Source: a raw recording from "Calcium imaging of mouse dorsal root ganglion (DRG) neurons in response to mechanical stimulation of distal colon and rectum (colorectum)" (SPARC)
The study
The authors keep DRGs from T12 to S1 connected to the colorectum ex vivo, stimulate the gut mechanically (distension, mucosal shear) and then chemically (acidic hypertonic solution, inflammatory soup), and record which neurons respond and in which ganglia.

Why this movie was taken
It is one of many recordings made to survey colorectal afferents. It shows the S1 ganglion of a male mouse, 23 weeks, zymosan group (treatment not explained in the record). The stimulus, read from the file name, is mucosal shear: fluid flow along the colorectal lining, 20-30 ml/min in the record. Onset times are not recorded. VGLUT2 sensory neurons express GCaMP6f (brighter when calcium rises); widefield. Only a small share of a ganglion's neurons serve the colon. Top: fluorescence as deposited, reduced in size. Bottom: same field, aligned, each spot's rise over baseline relative to its surroundings (black none, white 4%), lightly smoothed; it hides field-wide changes, and movement, focus shifts or debris can light it up. Rings or crescents there are probably dust. 175 frames, 0 to 34.8 s, one in 12 kept, so brief events can be missed. Scale unknown; the record's frame rate does not fit this file. Nobody chose it for what it shows; it may be uneventful.

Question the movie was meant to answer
Does calcium change in any neurons of this ganglion during the recording, and if so, which, when and for how long?

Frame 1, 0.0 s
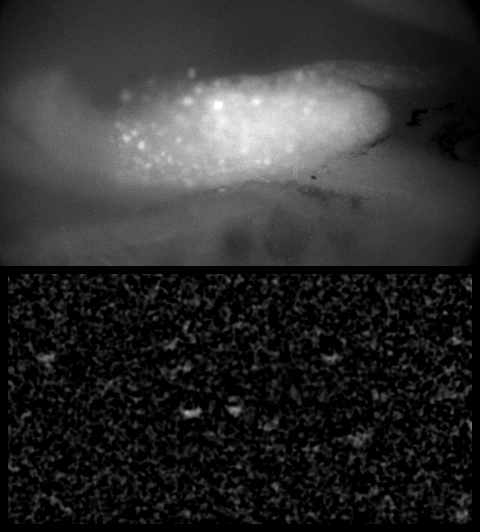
The S1 ganglion is at or near rest, with no soma showing a convincing calcium rise. It houses the cell bodies of sensory neurons, each sending one branch to the periphery and another toward the spinal cord. In a colorectal afferent, fluid shear across the lining can deform the nerve ending, either directly or through epithelial cells, opening cation channels. If the depolarization reaches threshold, spikes travel to the ganglion and invade the soma, where voltage-gated channels admit calcium and GCaMP6f brightens. In this kind of preparation, imaged at 100 frames per second, the soma signal resolved single spikes up to about 4 per second [PMC6513768]; with the thinner sampling here, a lone spike could still be missed.

The experiment asks which VGLUT2 neurons here respond to shear; most serve skin, muscle or other viscera and should stay silent.

Individual somata stand out at the tapered end and along the margins, while the thick middle glows diffusely, probably from overlapping and out-of-focus neurons. The brightest cell, near the upper margin, could hold more indicator or higher resting calcium; brightness alone does not show firing. The few short bars and crescents in the change map do not fit round somata, and some lie outside the ganglion, so they are probably dust rather than activity.

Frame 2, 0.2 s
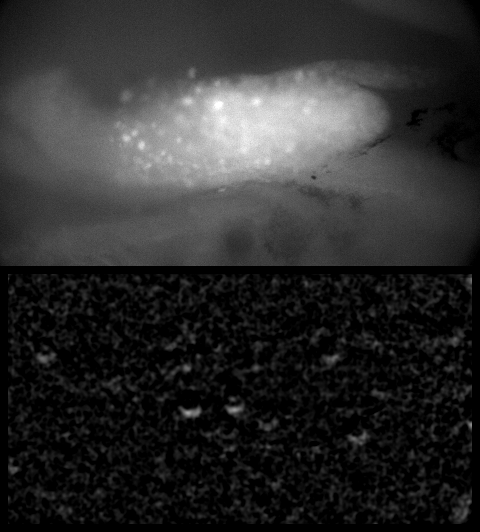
The ganglion is still effectively at rest: no soma shows a calcium rise that stands clear of the flicker over this fifth of a second. Two faint spots coincide with bright cell bodies near the upper margin. One was already there at the start and the other is barely above the noise, so neither counts as a response yet. Bright somata are also where a slight residual shift would most easily mimic a small rise.

The crescents keep their places and shapes, including those outside the ganglion, which strengthens the dust reading.

The interval is long enough for GCaMP6f to begin reporting a burst of spikes, since in other neurons it rises within tens to hundreds of milliseconds. The quiet therefore suggests that no visible neuron has just started firing strongly. It cannot exclude single spikes or cells hidden in the thick middle, and shear may not have begun.

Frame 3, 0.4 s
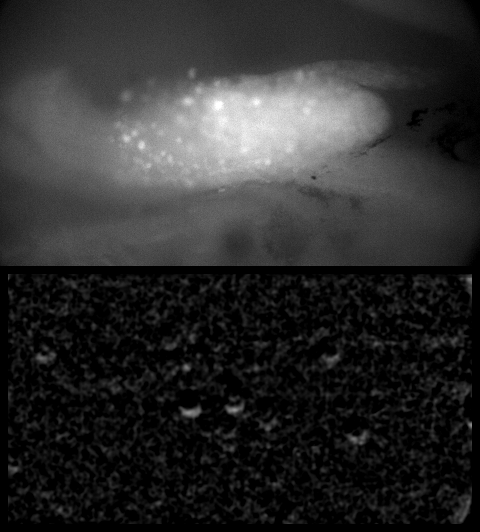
The ganglion stays at rest, and no neuron has begun a calcium rise. Of the two bright somata near the upper margin that carried faint spots, one has sunk back into the flicker. The other is still faintly lit but no stronger. A soma filling with calcium during a spike burst would be expected to keep brightening over these few tenths of a second, so the steady spot is more likely a small offset from baseline, through slight movement or slow drift in resting fluorescence, than the start of a response.

The crescents again hold still, several with a dark patch beside the bright edge. That pairing is what fixed dust would leave if the tissue had shifted slightly and been realigned, so the ganglion has probably moved a little relative to its baseline position.

The silence does not yet show that these neurons are insensitive to shear, because flow may not have started.

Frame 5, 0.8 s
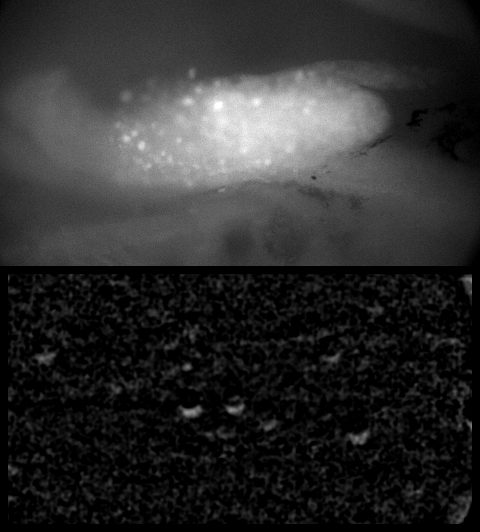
The ganglion remains at rest through 0.8 s, with no soma starting a calcium rise. The bright neuron near the upper margin keeps its faint spot at about the same strength. Over almost a second, a neuron firing a burst should either have accumulated calcium and brightened or, if the burst had ended, begun to fade. Its flat level therefore still favours a small baseline offset, although weak, steady firing that began before the recording could look similar.

A faint smudge near the somata at the tapered end is no stronger than the flicker and does not count as a response. The crescent toward the lower margin looks slightly more compact, but others, including one outside the ganglion, have also changed outline a little. Slight tissue movement relative to dust explains this better than calcium entering separate cells.

If shear has begun, it has not yet driven any visible neuron strongly.

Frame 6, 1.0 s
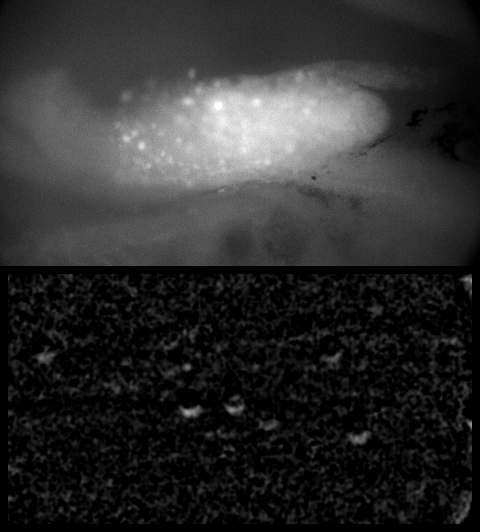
The ganglion stays at rest through 1.0 s: no soma has begun a calcium rise, and the crescents keep their places and shapes. The neuron near the upper margin holds its faint spot at the same level, now for a full second, while the brightest cell beside it shows no rise. A second bright soma further along that margin carries a barely visible speck, no stronger than the flicker around it. Such a speck could come from noise or a tiny shift of a bright cell, so it is not evidence of firing.

The quiet now covers time enough for a sustained spike train to have built up calcium in a soma. Either flow has not begun, or no visible neuron here is strongly driven by it. The second would be unsurprising, since few S1 neurons serve the colon and only some colorectal afferents in other studies respond to mucosal stimuli.

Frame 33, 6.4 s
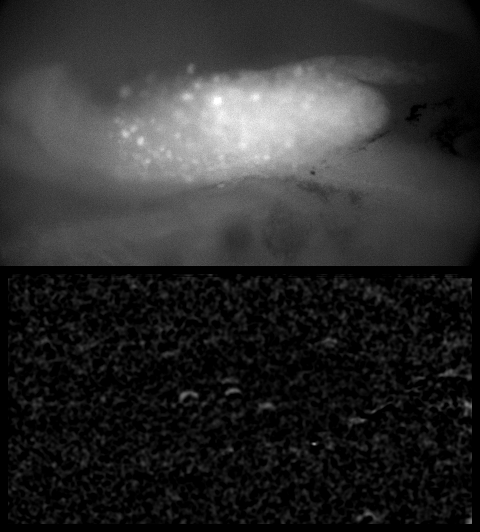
The ganglion has been pulled out of its resting position, probably because flow through the attached colorectum has begun, but no soma shows a calcium rise that stands clear of the flicker. It lay still until 4.8 s, then at 5.0 s jumped toward its upper margin, and it has since rocked back and forth without returning to its starting place. So abrupt a change from stillness to rocking fits a pump switching on better than slow gut contraction, though nothing in the recording marks the stimulus.

The neuron near the upper margin lost its faint spot as the tissue moved. That timing favours an offset of position or focus over firing that happened to stop then.

The central crescents now have their bright edge on the opposite side, as fixed dust would when tissue moves the other way from its baseline position, so the dust reading is much stronger. New thin streaks and a sharp point follow dark strands and a speck beside the ganglion, so they too reflect movement rather than neurons.

If flow did begin at 5.0 s, its onset drew no strong response from the visible somata; a very brief one could be missed.

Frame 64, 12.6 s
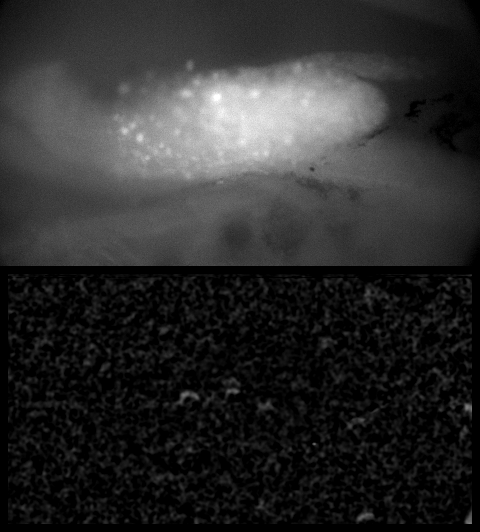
No neuron in the ganglion shows a convincing calcium rise by 12.6 s. The brightest soma and its neighbours near the upper margin, and the small somata at the tapered end, keep their relative brightness, and none has a matching round spot in the change map. Faint patches near the upper margin come and go without settling on a soma, so they are not responses. A neuron firing strongly now should hold enough calcium to stand out, but a brief burst since 6.4 s could have ended and cleared unseen.

The ganglion has rocked without pause since 6.4 s while staying displaced toward its upper margin. On some pulls, as at 8.8 and 9.8 s, the somata smear and streaks run along edges inside and outside the ganglion together, which separate cells filling with calcium would not do. An excised preparation has no breathing or heartbeat to move it, so pulsatile flow is a likely cause. Steady bath perfusion would have rocked the tissue from the start, and it did not, so flow through the colorectum, begun near 5 s, is the better guess. The movement still does not show that shear excited any afferent.

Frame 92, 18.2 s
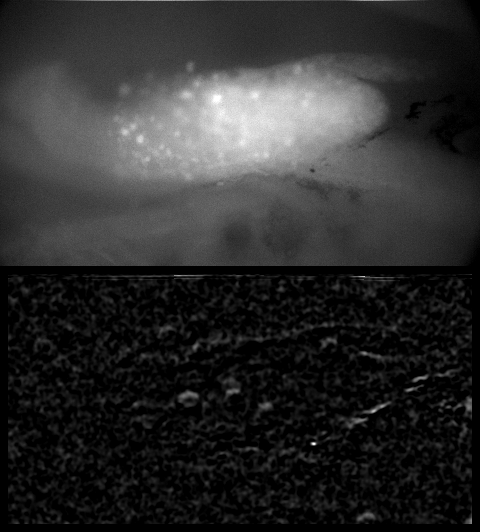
No neuron in the ganglion shows a clear calcium response by 18.2 s. The bright somata near the upper margin and the cluster at the tapered end keep their relative brightness. One small spot in the blunt half brightens by about 2% against its surroundings from 15.6 to 16.0 s and is gone again. A few spikes in a single neuron could do this, but the gain is close to the flicker, so it does not count as a response.

The rocking continues, and a few pulls are sharper than the rest. At 13.4 s the somata smear most strongly of all, and at 18.0 s they blur again, with streaks along the ganglion's margins and the dark strands beside it that build at 17.8 s and weaken by 18.2 s. Calcium entry would light separate somata and then clear over several tenths of a second or more, whereas these streaks follow edges inside and outside the ganglion together. The central crescents look more filled and rounded for the same reason.

These sharp pulls sit on a motion that was already running, so they are probably stronger or better-timed beats of it rather than a new stimulus. If the beats are pump strokes, the afferents have had about 13 s of flow without a strong, lasting response here.

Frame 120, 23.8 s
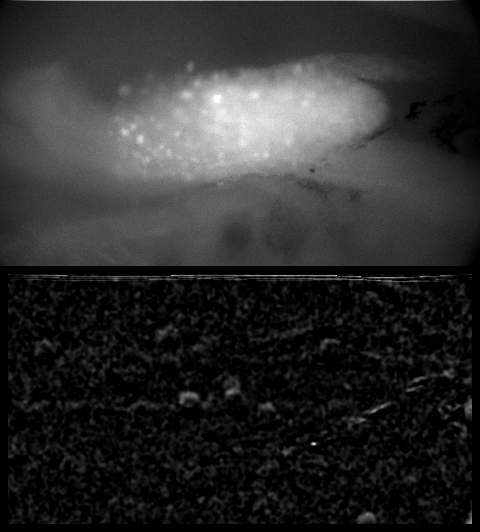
No neuron in the ganglion shows a clear calcium rise by 23.8 s, and nothing followed the sharp pull at 18 s. The bright somata near the upper margin and the tapered-end cluster keep their relative brightness. A speck in the blunt half, where a weak spot appeared briefly near 16 s, is just discernible at 23.8 s but no stronger than the flicker, so it is not yet a response. A soma firing strongly would stand out, although a brief burst could have cleared unseen.

The tissue keeps rocking. Streaks along the dark strands nearly vanish at 23.2 s, peak at 23.6 s and weaken by 23.8 s, while the dust patches stay put. The swings repeat every two or three sampled frames, too close to the sampling limit for their true rate to be read, but their persistence at similar size since about 9 s fits a mechanical pump better than slow gut contractions. If these pulses reach the colorectal lining, they are not visibly driving sustained firing in S1, where other work found only about a fifth of the few colorectal afferents to be shear-sensitive mucosal ones [PMC6513768].

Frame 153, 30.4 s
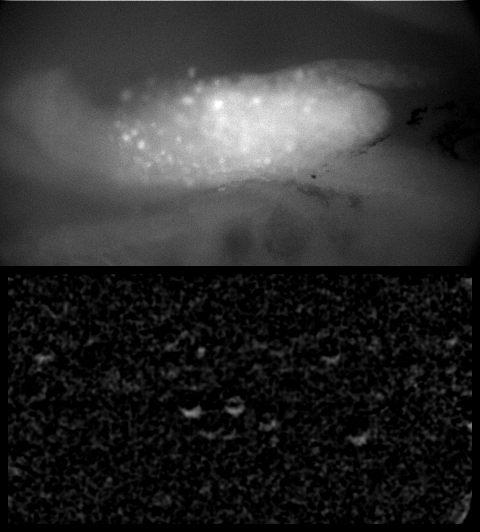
One neuron in the ganglion's blunt half has fired: a compact, round calcium rise climbs from 23.8 s, peaks at 24.2 s about 5% above its surroundings, and is back to baseline by about 25.4 s. The fast rise and slower fall fit a short burst of spikes. The spot stays on the same piece of tissue while the ganglion swings beneath it, and the same swings before and after do not light it, so movement and dust are poor explanations. It is the place that brightened weakly near 16 s, which hints that this cell had fired a little then too. It came about 19 s after the rocking began, so even if flow drove it, it did not answer flow onset.

The rocking stops at about 27 s, and the tissue settles close to its starting position, with the crescents' bright edge again on the lower side. If the pump caused the motion, flow ended here.

A second, small spot beside an upper-margin soma has brightened slowly, by about 3% since roughly 20 s, and holds through 30.4 s. It is not the spot seen there at the start, and it kept rising across the tissue's return, so position alone does not explain it. Slow calcium build-up or a local focus change could.

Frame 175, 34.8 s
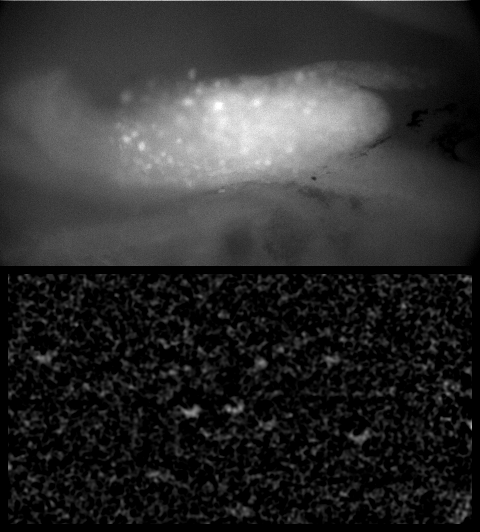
One neuron beside the upper margin is probably starting to fire as the recording ends. A compact spot, absent at 34.4 s, appears at 34.6 s and strengthens at 34.8 s, about 3% above its earlier level, just beyond the brightest cell and at the edge of the next bright soma along that margin. It is round and the size of a small soma. The ganglion has crept back almost exactly to where it lay in the first seconds, when no such spot was there, so displacement is a poor explanation. The last frame is grainier, but the spot stands above the other new specks. In a separate shear recording of this ganglion, a cell at the same place gave a strong rise lasting about 10 s, which makes a live, excitable neuron the likelier reading. Only later frames could show whether this rise lasts.

The tissue has been still, apart from this slow creep, since the rocking stopped, so the rise probably came well after flow. That suggests ongoing or delayed firing rather than a direct answer to shear.

The slow spot watched at 30.4 s neither grew much nor faded. Its steadiness fits a drift in focus or resting fluorescence better than a burst.

Other neurons show no clear response, though brief events may have been missed.

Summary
Colorectal sensory neurons can turn shear at their endings into spikes. Spikes that reach the S1 ganglion open calcium channels in the soma, and GCaMP6f reports the rise. Here one neuron in the blunt half gave a brief, clear rise, a second near the upper margin was probably starting one at the end, and the rest stayed quiet.

The ganglion itself moved. It lay still until 4.8 s, jumped toward its upper margin at 5.0 s, rocked continuously, and settled back at about 27 s. So sharp an on and off makes a flow period of roughly 5 to 27 s likely, though the pump was not recorded. In a distension recording of the same ganglion, displacements came in steps of nearly 5 s, matching the 5 s pressure steps described for this method [PMC6513768]; loading the gut therefore probably moves this ganglion, and the labelled seconds are probably about right.

A faint spot on one upper-margin soma is present before the displacement, lost during it and partly back afterward, which points to position rather than firing.

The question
The movie answers in part: yes, in one neuron and probably a second.

The blunt-half neuron rose from 23.8 s, peaked at 24.2 s about 5% above its surroundings and was back to baseline by about 25.4 s. A weaker brightening of the same cell at 15.6 to 16.0 s is near the noise. Both fall within the likely flow period, but 10 s or more after its start.

The upper-margin neuron was absent at 34.4 s and had gained about 3% by 34.8 s, after the motion had stopped; its duration is unknown. A third small spot near that margin brightened slowly by about 3% between roughly 20 and 29 s and stayed up, and may be drift.

If the displacement marks flow, about 22 s of shear drove no strong, lasting response among the visible somata. Single spikes, brief bursts and neurons in the thick, blurred middle could still be missed. The crescents are probably dust.

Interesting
1. The blunt-half neuron fires once, late in the flow. In other work, the S1 colorectal afferents that answered shear were all of the mucosal class, which ignores distension [PMC6513768], and I saw no clear rise at this place in the distension recording. It could be such a cell, or one firing spontaneously; one event cannot decide. Repeated, logged flow periods would show whether its bursts cluster within them.

2. The upper-margin neuron starts firing after the likely end of flow. In a separate shear recording of this ganglion, a cell at the same place rose strongly at about 1 to 2 s, before rocking began at about 3 s, and stayed up for about 10 s. Ongoing firing unrelated to shear is therefore my best guess, with moderate confidence. A long recording without stimulation would test it, and retrograde tracing would show whether it serves the gut.

3. The ganglion's reversible displacement may mark flow, transmitted along the attached nerve or through the bath. Logging the pump alongside video of gut and ganglion would test this; repeating flow with the nerve slackened would separate traction from bath movement.

